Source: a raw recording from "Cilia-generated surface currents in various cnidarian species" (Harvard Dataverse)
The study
The authors put fluorescent beads on live cnidarians of many groups (including corals, anemones, corallimorpharians, octocorals and jellyfish groups) and filmed them to trace any water movement along the body surface. There are usually three specimens or colonies per species; no treatments or controls are recorded.

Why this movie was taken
It is specimen #2 of Corynactis viridis, a corallimorpharian (in general, a skeleton-free polyp with knob-tipped tentacles around an oral disc). A concentrated suspension of 63-75 µm beads was applied at an unrecorded time. Single-view colour video under red fluorescence lighting: beads are bright dots or clumps, or discs when out of focus; tissue and background tints depend on the lighting. Neither tissue nor cilia are labelled. Orientation is unknown; the round black border is the edge of the optics. About 12 µm/pixel (inferred). 300 frames, 0.1668 s apart, 0.0 to 49.9 s of a 155 s video, overlapping the part the authors tracked; one frame in 5 kept. Beads can also move by sinking, leftover flow or the animal's own movements, and can stick in mucus; whole-view shifts and focus or brightness changes can come from the camera or operator.

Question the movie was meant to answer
Do beads move along the surface of this animal, and if so where, in which direction and how fast?

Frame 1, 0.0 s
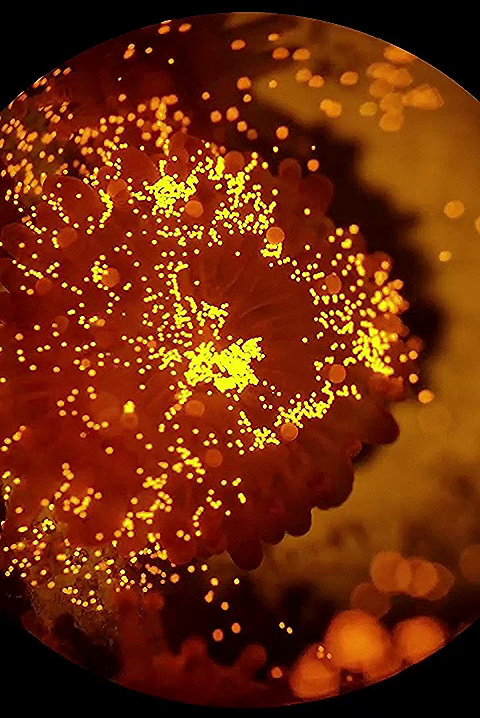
The animal is a single corallimorpharian polyp seen onto its oral face: a muscular, skeleton-free disc around a central mouth, edged by short tentacles. Each tentacle ends in an acrosphere, a knob packed in this group with stinging cells. Faint radial lines on the bare part of the disc probably mark where internal mesenteries attach beneath the thin oral tissue. In many anthozoans, ciliated epidermis and mucus move particles over such surfaces, either toward the mouth as food or outward as waste, while muscles bend the tentacles and disc. Whether this species drives such surface transport is what the beads will test, since neither cilia nor mucus is labelled.

The polyp is open, with its disc exposed and blunt, rounded tentacles fringing the margin. The regularly spaced pale discs around the oral disc are probably acrospheres pointing toward the viewer rather than defocused beads. Beads already lie unevenly over the animal: a dense mass near the disc centre, probably close to the mouth, a broken arc near the tentacle bases, and a largely bare sector of disc between them. That pattern could reflect ciliary sorting, mucus trapping or simply where the suspension landed; one frame cannot show movement or direction.

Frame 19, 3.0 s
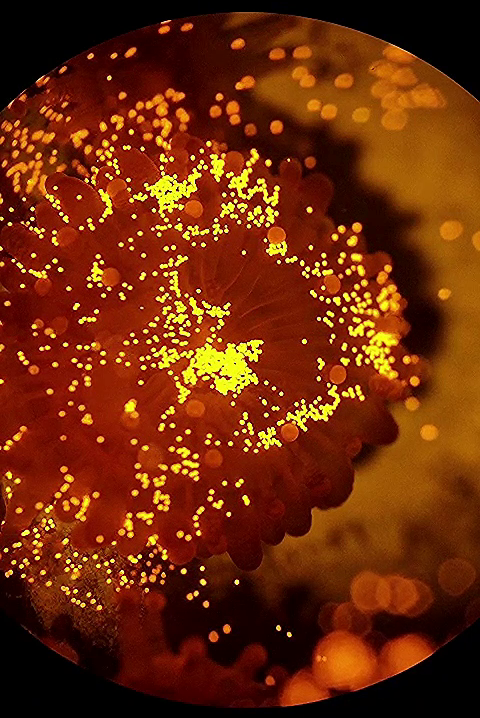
The polyp appears to be carrying beads slowly outward along the oral disc. Near the tentacle bases on the side with the bare sector, bead clusters edge toward the margin by roughly 60-120 µm, about 20-40 µm/s, while neighbouring acrospheres stay nearly still. This slippage past fixed tentacles argues against muscular bending or a whole-view shift. Ciliary beating, perhaps acting through mucus, is the probable cause, although sliding down a sloping disc could look similar over three seconds.

The central mass keeps its general shape and place, with no clear inward stream feeding it, so the beads there may be stuck in mucus or beyond effective outward transport. The bare sector gains few beads, as expected if particles are cleared from it rather than drawn toward the mouth.

Defocused beads beyond the margin move faster, up to roughly 180 µm/s, mostly in one general direction and independently of the polyp's radii. That suggests sinking or bulk flow rather than surface transport.

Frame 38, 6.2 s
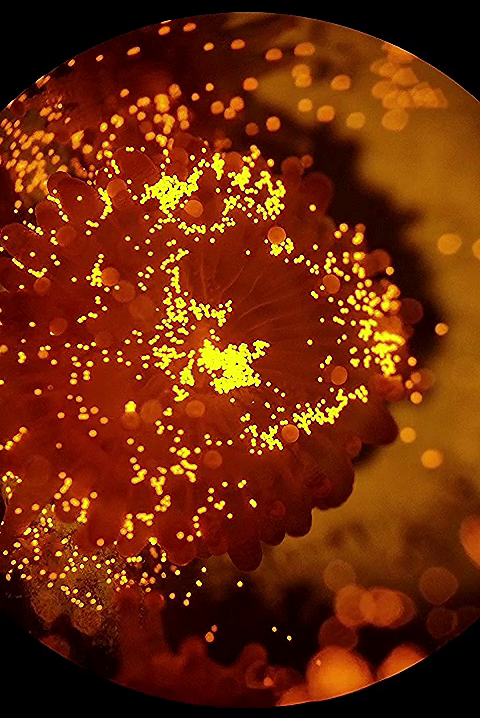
The polyp continues to move particles outward across the outer part of its oral disc, while the central mass rearranges more than it travels. Its free arm advances about 60 µm toward the bare sector, but the main body moves only some 20-30 µm. On the far side the mass splits: a clump stays behind while the rest of that edge draws in toward the point where the radial lines converge. The mouth therefore probably lies at or under this edge of the pile, and the rearrangement is not evidence of beads leaving it.

Beads near the tentacle bases around the bare sector advance outward at about 20-25 µm/s, while the acrospheres beside them also move outward, at only 5-7 µm/s. The disc is thus spreading slightly, but the beads slip past it. Such slow, coherent creep suggests cilia pushing a bead-laden mucus layer, perhaps as cleaning, though gravity on a sloping disc remains possible. Beads on the opposite side move little, so transport is uneven.

Defocused beads off the animal travel at about 60-160 µm/s in differing, even opposing, directions, contrary to my single-direction reading. Mixed water flow explains this better than sinking alone.

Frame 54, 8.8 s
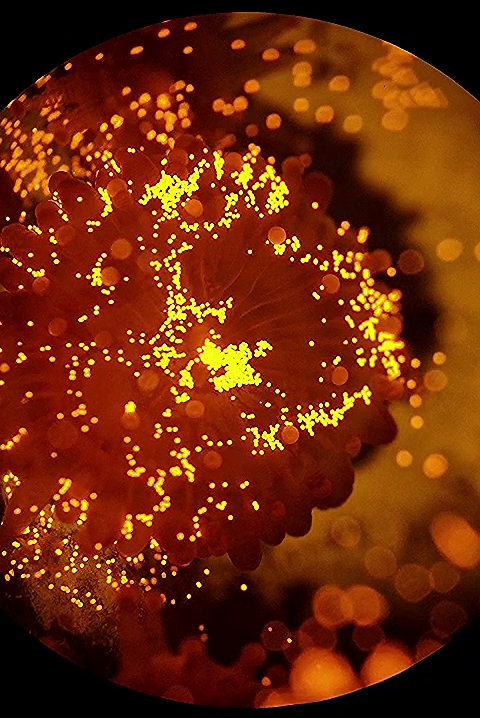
The polyp keeps moving beads slowly outward across the sector of its disc beside the central mass. Clusters near the tentacle bases there advance roughly 40-70 µm, about 15-25 µm/s, past tentacles that hold almost still, so bending contributes little. This steady pace fits cilia propelling particles, perhaps bound in mucus, though a sloping disc could still help. The central mass largely keeps its shape; only beads along its outer side edge toward the margin. Cohesion in mucus, or the load of the pile, probably slows its dispersal. I see no net gathering toward the presumed mouth.

Some pale discs over the polyp are defocused beads, not acrospheres as I suggested: they glide nearly 200 µm/s across the radial lines while other discs stay fixed. Beyond the margin, beads pass alongside the tentacles at about 140 µm/s, while more defocused ones travel the opposite way. Water therefore shears at different depths above and around the animal, and this faster flow cannot be credited to its surface cilia.

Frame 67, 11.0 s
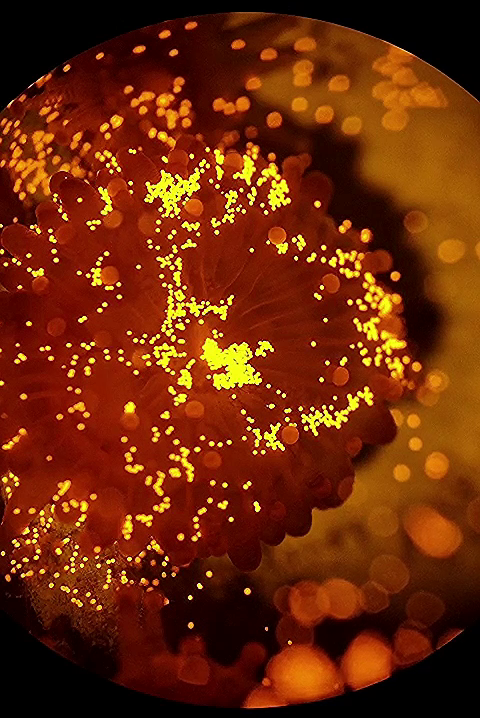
The polyp's outward transport now shows along more than one radius, consistent with ciliary clearing away from the mouth. On the bare-sector side, beads near the tentacle bases advance at about 20 µm/s, the fastest near 35-40 µm/s. Beads in the outer part of the column also edge toward their own margin, by roughly 20 µm (about 10 µm/s), past an acrosphere that scarcely moves. Beads leaving along differing radii cannot come from a view shift or one uniform slope, although sliding off a domed disc remains possible. Beads directly across the presumed mouth from the bare sector show almost no net movement, so the pattern is not fully radial.

The central mass hardly travels: its body and free arm advance no more than about 15 µm, little more than the disc itself spreads, while its far edge draws in by some 40 µm. Mucus binding or sheer load probably holds it together. The tentacles show no visible feeding response.

Above and around the animal, the water remains independent of this creep: strongly defocused beads travel at about 160-220 µm/s, while others near the margin go the opposite way at about 110-125 µm/s.

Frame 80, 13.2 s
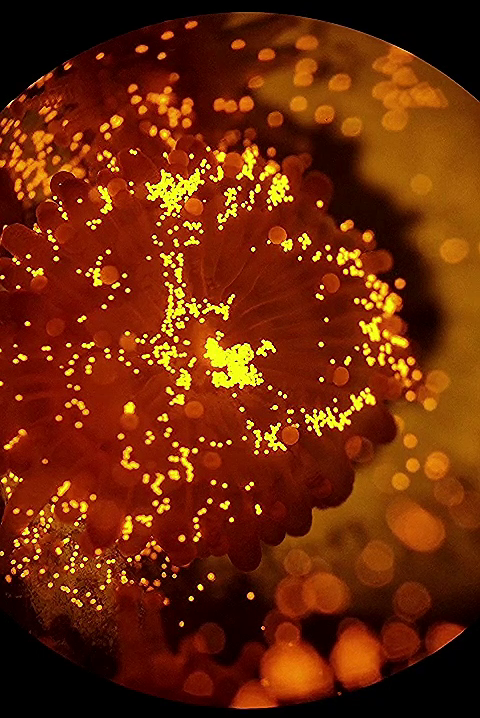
The polyp's slow surface transport continues unevenly, strongest across the bare sector near the tentacle bases. Beads there advance about 40-65 µm (18-30 µm/s), while the acrospheres beside them move outward at only 2-4 µm/s, so neither muscular bending nor spreading of the disc is carrying the beads. The central mass shifts only about 10-20 µm into the sector and keeps its outline, which suggests that mucus or bead-to-bead adhesion resists the cilia probably at work beneath it, though sliding down the disc remains possible.

The bead column keeps edging toward its own margin at roughly 7-13 µm/s, past an acrosphere that barely moves, much as before. Beads directly across the presumed mouth from the bare sector still show almost no net movement. Outward clearing therefore runs along several radii but is strongest on the bare-sector side.

Close to the tentacle margin, some beads pass along the animal at about 50-130 µm/s, while defocused ones near the tentacle tips go the opposite way at roughly 200-240 µm/s. The polyp's tentacles do not respond, and these opposed flows still look like ambient water movement.

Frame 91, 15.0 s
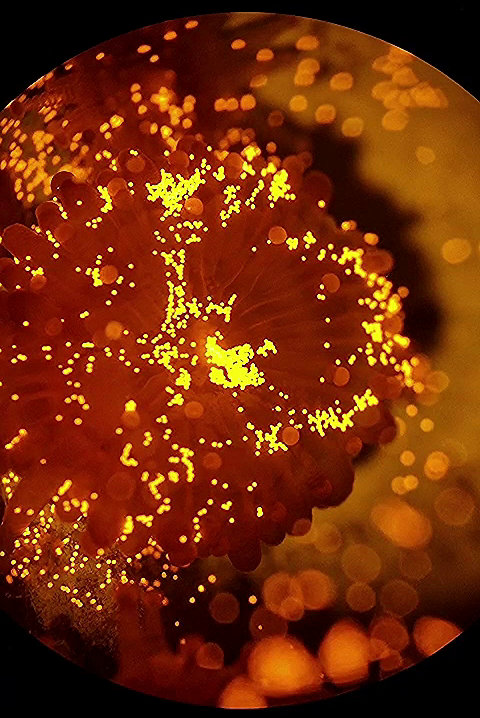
The polyp keeps moving particles slowly outward across the bare-sector side, but only slightly in this interval. Scattered beads and small clusters near the tentacle bases shift about 30-55 µm, roughly 15-30 µm/s, while the central mass advances no more than about 25 µm and keeps its outline. Mucus or crowding probably makes the pile resist cilia beneath it more than single beads do. On the opposite side of the presumed mouth, beads scarcely move, so clearing still looks lopsided.

The overlying water is much faster and does not match this creep. Defocused beads travel toward and over the tentacle tips at about 200 µm/s, while sharper beads just off the margin move the opposite way at about 115-140 µm/s. These opposed flows make it less likely that one current drags the surface beads, though they do not exclude sliding. The tentacles show no visible bending or capture as beads pass over them.

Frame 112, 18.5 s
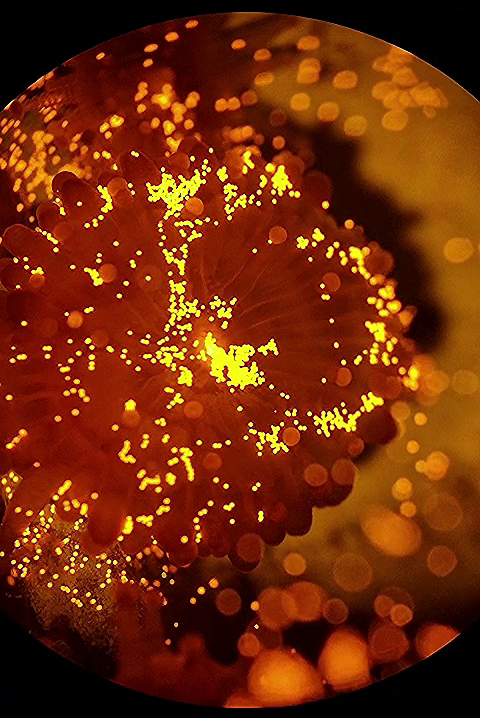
The polyp begins to draw beads toward the centre while its bare sector still clears. On the side of the presumed mouth away from the bare sector, beads that had been nearly still now move inward to the far edge of the pile, mostly at about 15-20 µm/s and the fastest at 35-50 µm/s. This is the first coherent inward transport, and it reaches only beads close to the mouth, as expected if a local ciliary or mucus pull switches on there. Over the bare sector, clusters near the tentacle bases still move outward about 55-95 µm (15-26 µm/s) against 1-7 µm/s for the acrospheres, so ciliary clearing remains probable. The body of the pile barely shifts.

Beside the mouth, a short bridge of beads off the column pulls free and bunches into a compact clump on its bare-sector side, opening a gap. A strand of mucus parting under opposing pulls could explain this; movement of the mouth rim is an alternative. No bead is seen entering.

Beyond the bare-sector margin, bead clumps lie just outside the tentacle tips, as expected if the edge sheds particles. A defocused bead drifts inward over the tentacles at roughly 250 µm/s while others pass oppositely at about 90-140 µm/s. The tentacles do not respond.

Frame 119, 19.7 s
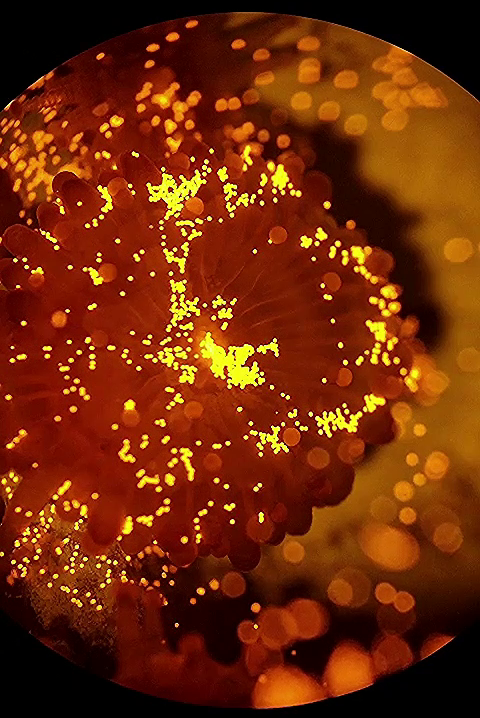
The polyp continues both movements in this short interval: clearing at the rim and gathering at the centre. Across the presumed mouth from the bare sector, beads near the pile move inward about 35 µm, close to 30 µm/s, faster than over the previous interval. On the bare-sector side, clusters approaching the tentacle bases shift about 15-30 µm outward, roughly 15-27 µm/s, past acrospheres spreading at only 3-6 µm/s. The pile's core and its short arm stay essentially in place between the two. Opposite directions on one disc fit cilia, or mucus pulled by them, acting differently near the mouth and near the rim; sliding down a single slope fits poorly.

The clump that separated beside the mouth stays compact and apart from the column, neither rejoining nor being carried off. Its bunching was therefore probably a brief release, perhaps of a mucus strand, rather than the start of steady transport.

Defocused beads near the tentacle tips move inward at about 180-230 µm/s, while sharper ones off the margin go the opposite way at about 120-135 µm/s. The tentacles hold still, and this faster motion remains best explained by ambient water flow.

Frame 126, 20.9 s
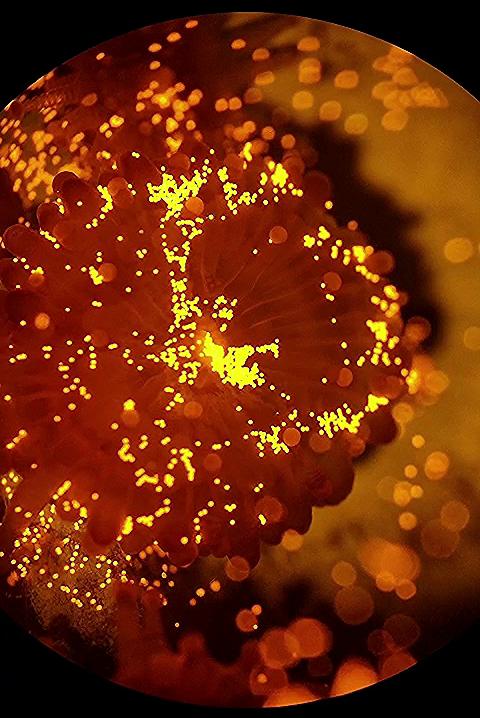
The polyp goes on gathering beads at its centre and clearing them at its rim, with no change of direction that this 1.2 s interval can resolve. Across the mouth from the bare sector, beads near the pile move inward about 40 µm (near 33 µm/s), and the inner column begins to lean the same way at roughly 10-15 µm/s. On the bare-sector side, clusters near the tentacle bases shift only about 15-30 µm outward (12-25 µm/s), while the pile's core and the separated clump stay essentially in place. Cilia, probably through mucus, remain the likely drive in both places.

Overlying water provides a useful contrast on the gathering side: one defocused bead glides outward there at nearly 180 µm/s while focused surface beads nearer the mouth move inward. Water above the polyp is therefore not dragging that layer toward the mouth. Near the tentacle tips, other defocused beads move inward at 170-230 µm/s as sharper ones beyond the margin pass the opposite way at about 115-125 µm/s. The tentacles neither bend nor capture them.

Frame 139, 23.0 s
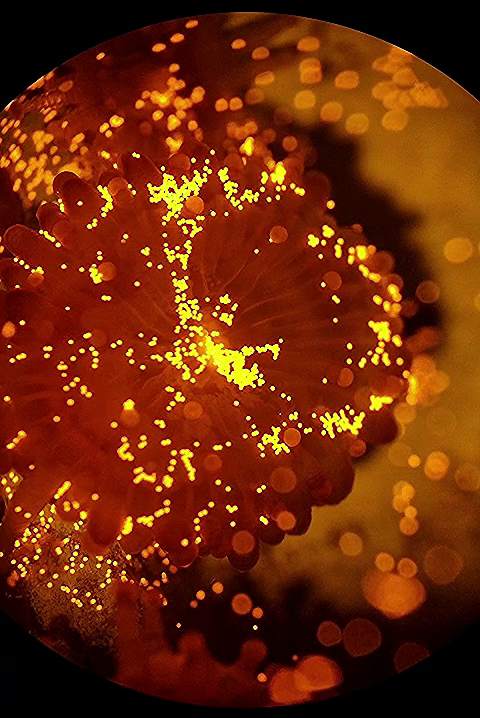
The polyp's inward gathering now comes from several sides of the mouth. Beads across from the bare sector approach the pile at about 25-30 µm/s, the inner edge of the column leans toward it at about 16-20 µm/s, and the separated clump on the bare-sector side also starts toward it at nearly 20 µm/s. Beads closing in from differing directions fit cilia drawing mucus toward the mouth better than a one-way drift or sliding. Movement of the mouth rim could add to this, but no bead is seen being swallowed. The central pile keeps its place and shape.

Outward clearing of the bare sector is weakening: beads near the tentacle bases move about 25-50 µm (11-22 µm/s), of which the spreading disc itself accounts for 3-5 µm/s. The bead-laden margin is thinning, and clumps hang just beyond the tentacle tips, probably shed from them.

Beyond the tentacles, opposed water flows persist: beads move at about 110-140 µm/s past more defocused ones travelling the other way at up to about 200 µm/s. The tentacles do not react.

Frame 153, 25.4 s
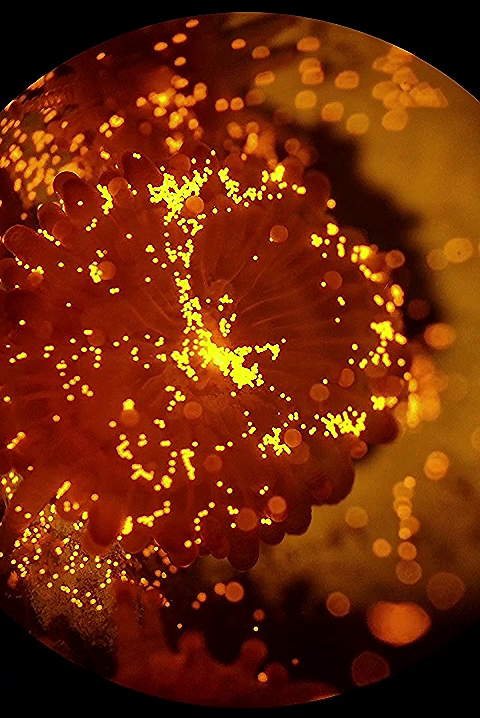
The polyp's inner disc is now converging on the mouth from at least three sides. Beads across from the bare sector approach at about 20-30 µm/s, the inner half of the column edges in by 40-60 µm (roughly 20 µm/s), and the clump on the bare-sector side moves the opposite way to both, inward at over 30 µm/s. The column's outer end barely moves. Opposed motions meeting at one place rule out a single tilted slope or current; cilia pulling mucus inward, perhaps helped by the lips, are the likelier cause.

Clearing at the rim has nearly run down: clusters by the bare-sector tentacle bases advance only about 25-45 µm (8-18 µm/s), and the acrospheres beside them move outward at 4-7 µm/s. Much of what remains is the disc spreading, with the beads riding on it.

Off the margin, a large, strongly defocused clump travels at about 145 µm/s in the same direction as sharper beads at about 80-110 µm/s, while other defocused discs go the opposite way at 110-190 µm/s. So I was too simple in pairing blur with direction: blur does not show whether a bead is above or below focus. Sinking may add to the clump's motion. The tentacles show no response.

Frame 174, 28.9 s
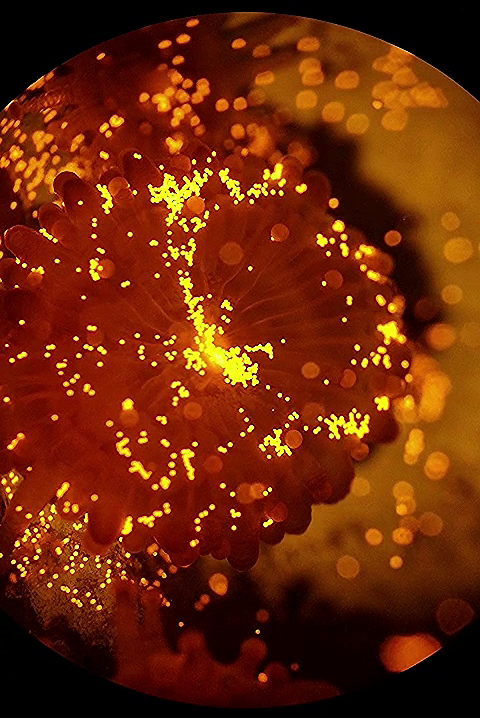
The polyp now draws central material inward from every side, including the bare sector. The pile's short arm pulls back by roughly 80 µm, against its earlier outward creep, while beads across the mouth approach at about 35 µm/s and the inner column and the small clump at about 15-20 µm/s. A glow also brightens along the centre of the pile, where beads crowd together. Cilia pulling a shared mucus sheet could do this; contraction of the mouth rim is an alternative. No bead is seen entering a mouth. One sharp bead in the bare sector also travels inward, about 50 µm/s, although it may be riding in water just above the tissue.

At the margin, clusters still edge outward by about 35-70 µm (10-20 µm/s), but the acrospheres beside them move outward at 3-6 µm/s, so active clearing is slight. Meanwhile the bead-laden rim thins and a band of defocused clumps thickens just beyond it. The animal is probably shedding those beads over its tentacle tips, though ambient flow could deliver some.

Off the margin, opposed flows persist, about 60-120 µm/s one way and up to 170-200 µm/s roughly the other, without a visible tentacle response.

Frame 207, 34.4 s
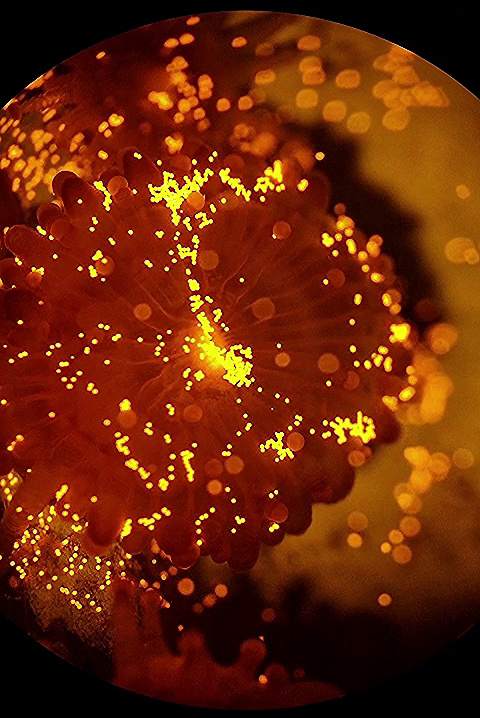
The polyp's centre now gathers material more strongly. The pile's short arm pulls back about 250 µm and folds into the pile at a fairly steady 40-55 µm/s. Loose beads across the mouth draw in at about 40 µm/s, the neighbouring column thins and closes in at about 20 µm/s, and the pile's visible area shrinks by roughly a sixth. Convergence from all sides fits cilia drawing mucus inward, a contracting mucus mass or movement of the mouth rim better than sliding down one slope. Inward transport for feeding is now the better reading, although no bead is seen being swallowed and the smaller pile may only be stacked.

Near the bare-sector margin, clusters advance about 65-100 µm outward (12-19 µm/s), but the acrospheres next to them move at 6-7 µm/s in the same direction, and beads touching them keep nearly the same pace. The rim's residual motion is therefore largely the disc spreading, probably by relaxing or inflating, rather than ciliary clearing. Clumps still accumulate just beyond the tips. The tentacles hold still as faster water passes in opposing directions at about 70-170 µm/s.

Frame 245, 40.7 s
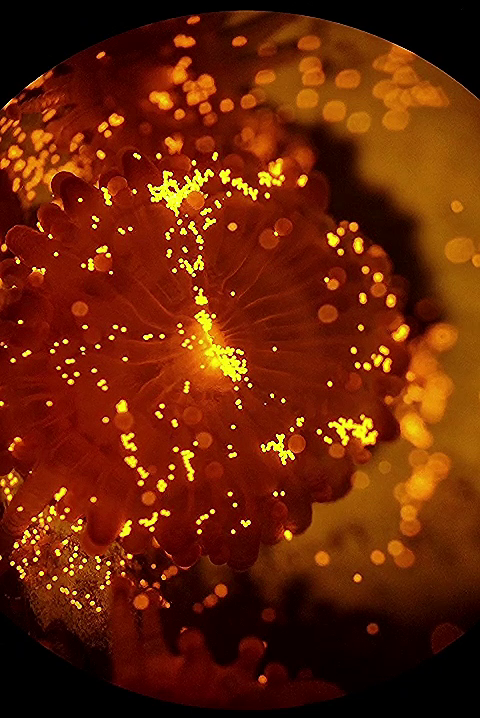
The polyp draws central material inward from farther out and faster. Beads across the mouth from the bare sector travel about 320-370 µm toward it (50-60 µm/s), the inner column follows, the pile's tip retreats about 100 µm, and a pair of focused beads, still at first, then moves inward by about 200 µm (near 40 µm/s after about 36.5 s). The pile shrinks by about a quarter even as beads arrive, so swallowing is probable, though stacking is possible and no bead visibly enters a mouth. Inward transport over the surface, by cilia or mucus, explains this best.

Clusters around the bare-sector margin now move outward no faster than the acrospheres beside them, about 2-8 µm/s, so they ride on the spreading disc rather than being cleared across it. One small group is an exception: it travels about 200 µm along a marginal tentacle to its edge (about 30 µm/s). Cilia shedding particles from tentacle tips would fit, though slight bending of that tentacle may contribute.

Beads tracked off the margin drift at about 70-110 µm/s, but a defocused bead still crosses above the disc at about 200 µm/s, so the overlying water has not come to rest.

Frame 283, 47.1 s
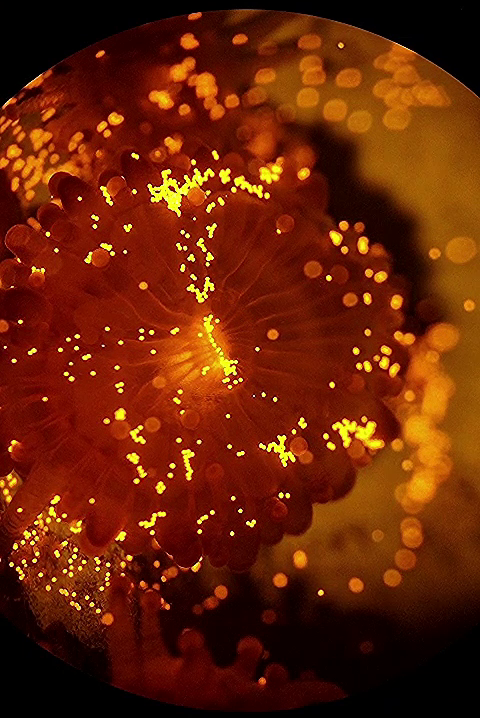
The polyp is now most probably swallowing the central beads. The broad pile thins to a narrow, slit-like line, its area falling by nearly half, while loose beads arrive and no outgoing stream appears. As surface beads vanish, a diffuse glow strengthens under the oral tissue on the side of the slit away from the bare sector, split into radial bands from about 43 s. Ingested beads shining through translucent tissue between mesenteries would explain this, though beads tucked under a folded lip could look similar. The mouth therefore probably runs along this slit, beneath the former pile.

Beads converge from several sides: the column's inner end advances about 360 µm (55-60 µm/s), beads across from the bare sector about 320-420 µm (50-65 µm/s), and a bead on the bare-sector side about 330 µm (50 µm/s). Neither one slope nor one current predicts this. Cilia moving mucus inward, with pharyngeal cilia or lip muscle drawing beads in, fits better.

Most outer clusters only follow the slowly spreading disc. The bead group that had reached a tentacle's edge, however, leaves it and moves about 330 µm in total, out of focus into the water. Shedding from tentacle tips thus does occur. The tentacles remain largely still.

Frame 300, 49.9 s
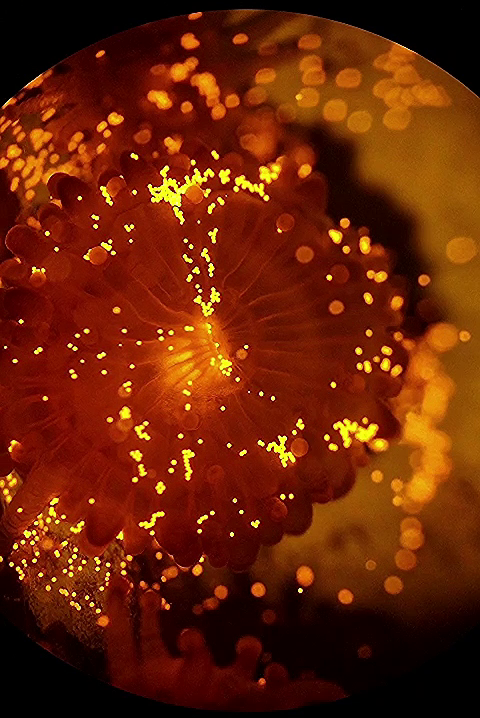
The polyp is probably still swallowing, and the central beads along the slit have thinned from a nearly continuous line to a sparse row, with no stream leaving. The banded glow beneath the oral tissue strengthens and spreads a little on one side, as expected if beads lie inside between mesenteries, though a folded lip could still hide them.

The column's inner end advances about 160-180 µm to the slit (roughly 55-65 µm/s) while its marginal end stays nearly fixed, so the pull is strongest near the mouth. Beads across from the bare sector approach faster, about 200-220 µm (73-79 µm/s), even as defocused beads above that half of the disc glide outward at about 140-150 µm/s. Water overhead therefore cannot be dragging them; cilia, probably through mucus, are the likelier drive. On the bare-sector side, surface beads approach at about 15-60 µm/s and the overlying water also moves inward, at about 150 µm/s, so drag there remains possible.

Some inner clusters now edge inward, while most marginal clusters keep pace with the tentacles beside them. Outward clearing thus no longer dominates, although a true ciliary reversal is unproven.

